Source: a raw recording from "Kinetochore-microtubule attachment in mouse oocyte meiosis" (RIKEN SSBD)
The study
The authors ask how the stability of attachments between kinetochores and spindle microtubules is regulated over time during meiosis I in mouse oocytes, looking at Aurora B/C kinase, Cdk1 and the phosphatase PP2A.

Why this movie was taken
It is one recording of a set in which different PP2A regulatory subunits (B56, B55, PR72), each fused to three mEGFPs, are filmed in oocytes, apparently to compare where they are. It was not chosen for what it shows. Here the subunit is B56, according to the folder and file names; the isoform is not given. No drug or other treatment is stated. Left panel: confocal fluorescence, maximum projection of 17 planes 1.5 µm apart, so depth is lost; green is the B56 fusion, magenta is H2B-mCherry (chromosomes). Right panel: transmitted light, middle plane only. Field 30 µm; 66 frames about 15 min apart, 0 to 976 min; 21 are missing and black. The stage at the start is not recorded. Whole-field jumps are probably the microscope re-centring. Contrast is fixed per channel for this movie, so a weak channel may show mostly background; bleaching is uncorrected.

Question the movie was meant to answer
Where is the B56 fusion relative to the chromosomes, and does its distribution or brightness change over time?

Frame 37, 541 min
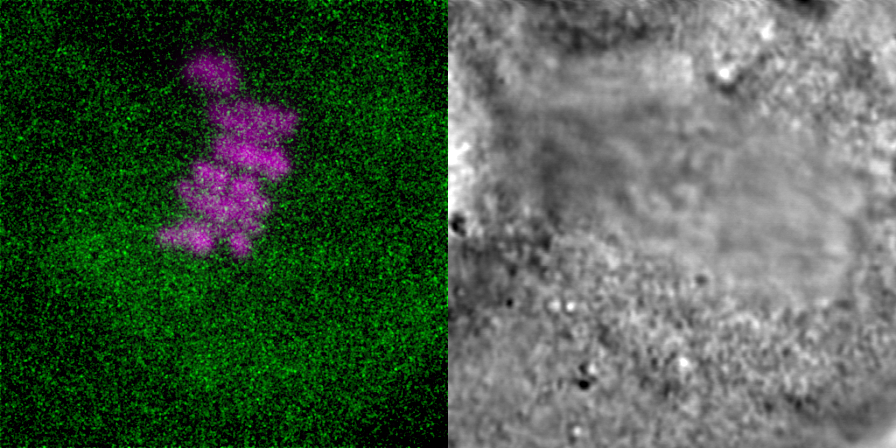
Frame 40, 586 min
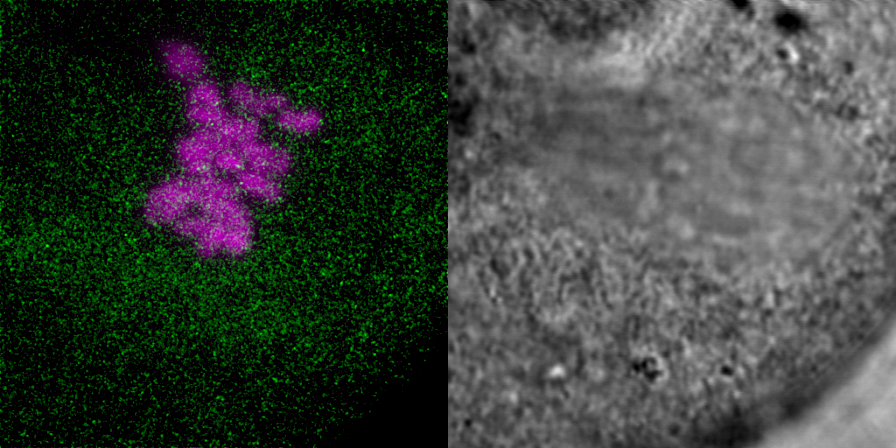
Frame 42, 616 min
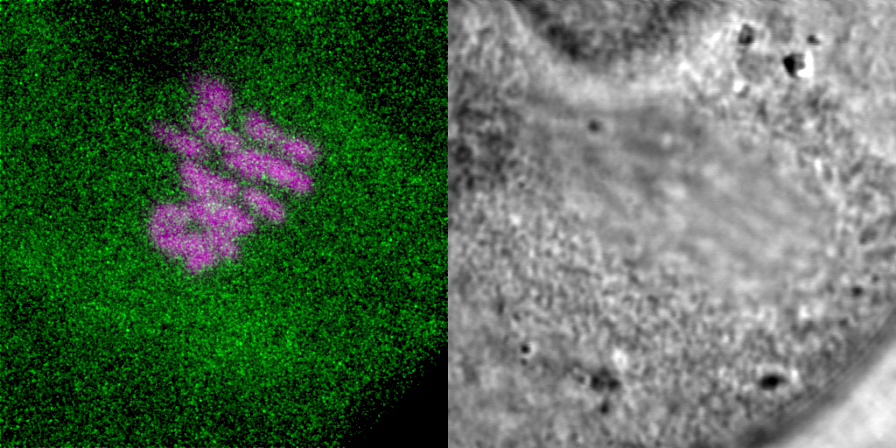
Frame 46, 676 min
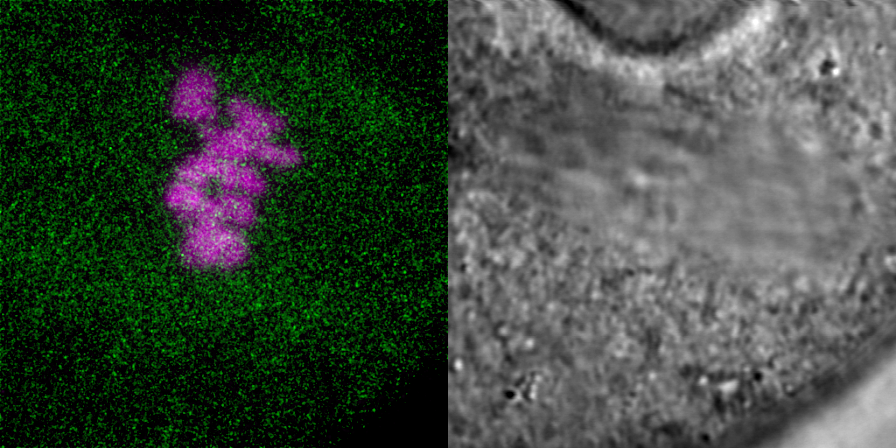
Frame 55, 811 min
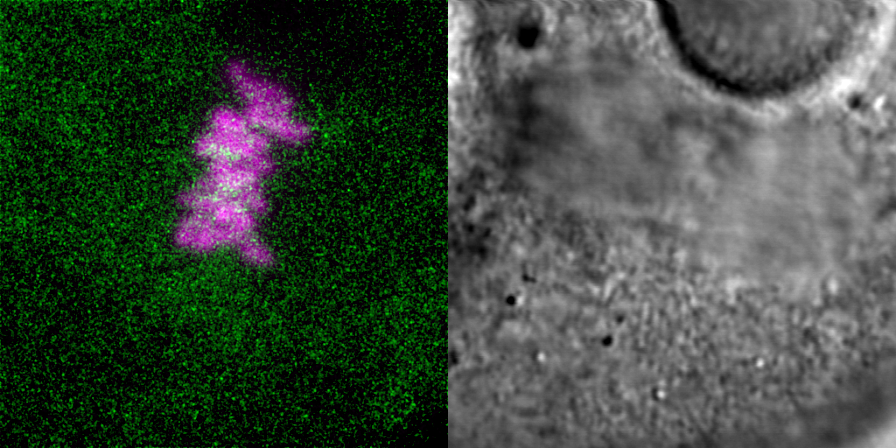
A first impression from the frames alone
B56 builds up on meiosis II chromosomes while the cytoplasmic signal falls. Seen: B56 is below its surroundings over the compact chromatin at 420-435 min, slightly above them at 541 min, clearly above by 676-691 min, and more than three times the adjacent cytoplasm at 976 min (earlier notes). The excess persists when the cytoplasm dips (871, 976 min). At 360 min bright H2B in dim cytoplasm showed none. Known: B56 binds BubR1 at kinetochores and shugoshin at centromeres. Inference: a slow build-up over about 7 h suggests a recruiter that accumulates during arrest, or loss of a competitor, rather than a one-step recruitment at spindle assembly. Caveats: green emission from immature or dense mCherry, and the maximum projection.

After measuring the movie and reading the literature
Green B56 signal grows on egg chromosomes
In two of four mouse eggs filmed with a tagged phosphatase subunit (B56), green light over the chromosomes clearly grew for hours during the second meiotic division, but no egg carrying only the red chromosome label was filmed, so it is not proven that the extra light is B56.

The deciding test, an oocyte with H2B-mCherry alone filmed as long, does not exist in this set, and neither do single planes. What follows is therefore about a green signal, not proven B56.

The main oocyte passes through meiosis I, divides around 400-480 min and holds a second plate until 976 min. Green over chromatin is at or below its surroundings in MI, then climbs: about zero, 0.6, 2.5 and 4.1 noise units in MI and early, middle and late MII, while the same mask on bare cytoplasm stays near zero. At equal H2B brightness and equal cytoplasmic level, MI and MII values do not overlap, in this oocyte and in L11. A constant leak of red into green cannot do that. The other half of the claim fails: the cytoplasm shows no downward trend in MII, and the 'more than threefold' ratio partly reflects a dim, clipped background.

The rise is clear in two of four B56 oocytes, main and L11. In L11, about 98% of 57 separated chromosome blobs were above their surroundings in MII, against 45% of 151 in MI. It is barely above its control in L18 and absent in L19. The one B55 and one PR72 oocyte opened show none. These negatives are weak: bright cytoplasm in a maximum projection can mask a fixed signal, and the PR72 oocyte was filmed on another day with less H2B and an abnormal division.

Several measurements speak against B56 as the source. Within a frame, green follows H2B (r 0.65 in main, 0.41 in L11). The red label brightens alongside. The excess is about the same size although cytoplasmic green differs about 18-fold between oocytes. There are no resolved centromere spots. Green is narrower than H2B along the axis in main but not in L11, and the projection itself can favour the thick middle of a plate. On the other side, the excess varies more between L11 chromosomes than H2B does, noise included.

I put B56 held on MII chromosomes at about 50%, time-dependent green emission from the mCherry label at about 35%, and projection or noise at about 10%. A slowly accumulating recruiter, as the reader inferred, is untested.

The source abstract describes progressive recruitment in MI only; the paper could not be opened. The nearest opened account, PMC7072534, likewise concerns MI. Antibody data show PP2A-A falling, not rising, in ageing MII eggs. What is left as possibly new is a further rise in MII, in two of four oocytes, pending the red-only control.

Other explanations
1. Time-dependent green emission tied to H2B-mCherry (immature, photoconverted or newly made): about 35%. For: within-frame correlation with H2B, parallel red rise, chromosome-wide pattern, size independent of B56 expression. Against: a constant linear leak is excluded by H2B-matched MI/MII values; PR72, with dim cytoplasm, shows none, but its H2B is about 2.5 times lower in noise units, it was filmed on another day and its division looks abnormal. 
2. Maximum projection, noise and black-level clipping as the whole cause: about 10%. They inflate the ratio and can create central enrichment where more planes contain chromatin. Shifted masks give about zero in main but not in L18, where the null is 2.88. 
3. Plate orientation or compaction: under 5%. L11 has 3.65 in mid MII, with many face-on plates, and 0.49 in MI with edge-on plates. 
4. The reader's slow recruiter or lost competitor is one version of the main explanation, untested; continued expression of the injected fusion is another.

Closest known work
Nearest opened: PMC7072534 (passages, review): it summarises the source paper, with B56 accumulating at kinetochores in MI, and the BubR1 and Sgo2 pools. Left as new: a possible further rise on MII chromosomes, unproven. 
PMC8967304 (opened): PP2A-A at MII kinetochores by antibody, DECREASING at 12 h of post-ovulatory ageing; other subunit, opposite direction. 
PMC12436617 (opened, passages): Sgo2 displaced at MI exit and recruited again at high levels into metaphase II; a possible recruiter, not B56. 
PMC4703885 (opened, passages): Cdk1 promotes PP2A-B56 binding to RepoMan on mitotic chromosomes; cultured cells. 
PMC8629431 (opened, passages): pericentromeric protection in MI and MII; no B56 time course in those passages. 
PMC6398977 (abstract only): B56 isoforms at centromere or kinetochore in mitosis. 
No paper found reports a multi-hour rise of B56 on MII chromosomes; the search covers open titles and abstracts only.

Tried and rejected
Raw in/out ratio: inflated by clipping and small denominators. Constant linear bleed-through: rejected by H2B-matched comparison. Whole-ring excess in anaphase and polar-body frames: spoiled by bright extracellular green debris and oocyte edges. L19 and B55 as clean negatives: downgraded, since a simulation hides a fixed excess when cytoplasm is bright and chromosomes exclude some of it; the simulation's units do not match the data, so only its direction is used. Split-half test for green structure not explained by H2B: uninformative, because chromatin-free ring pixels give nearly the same reliability (0.84-0.93 vs 0.88-0.94), so neighbouring pixels are not independent. Residual green scatter in chromatin is 1.2-4.5 times the ring's in main, but brighter pixels are noisier, so this does not prove separate structure. Polar-body chromatin as control: not measured. Not run, because not in the data: H2B-mCherry-only, mEGFP-only, single planes, a centromere marker.

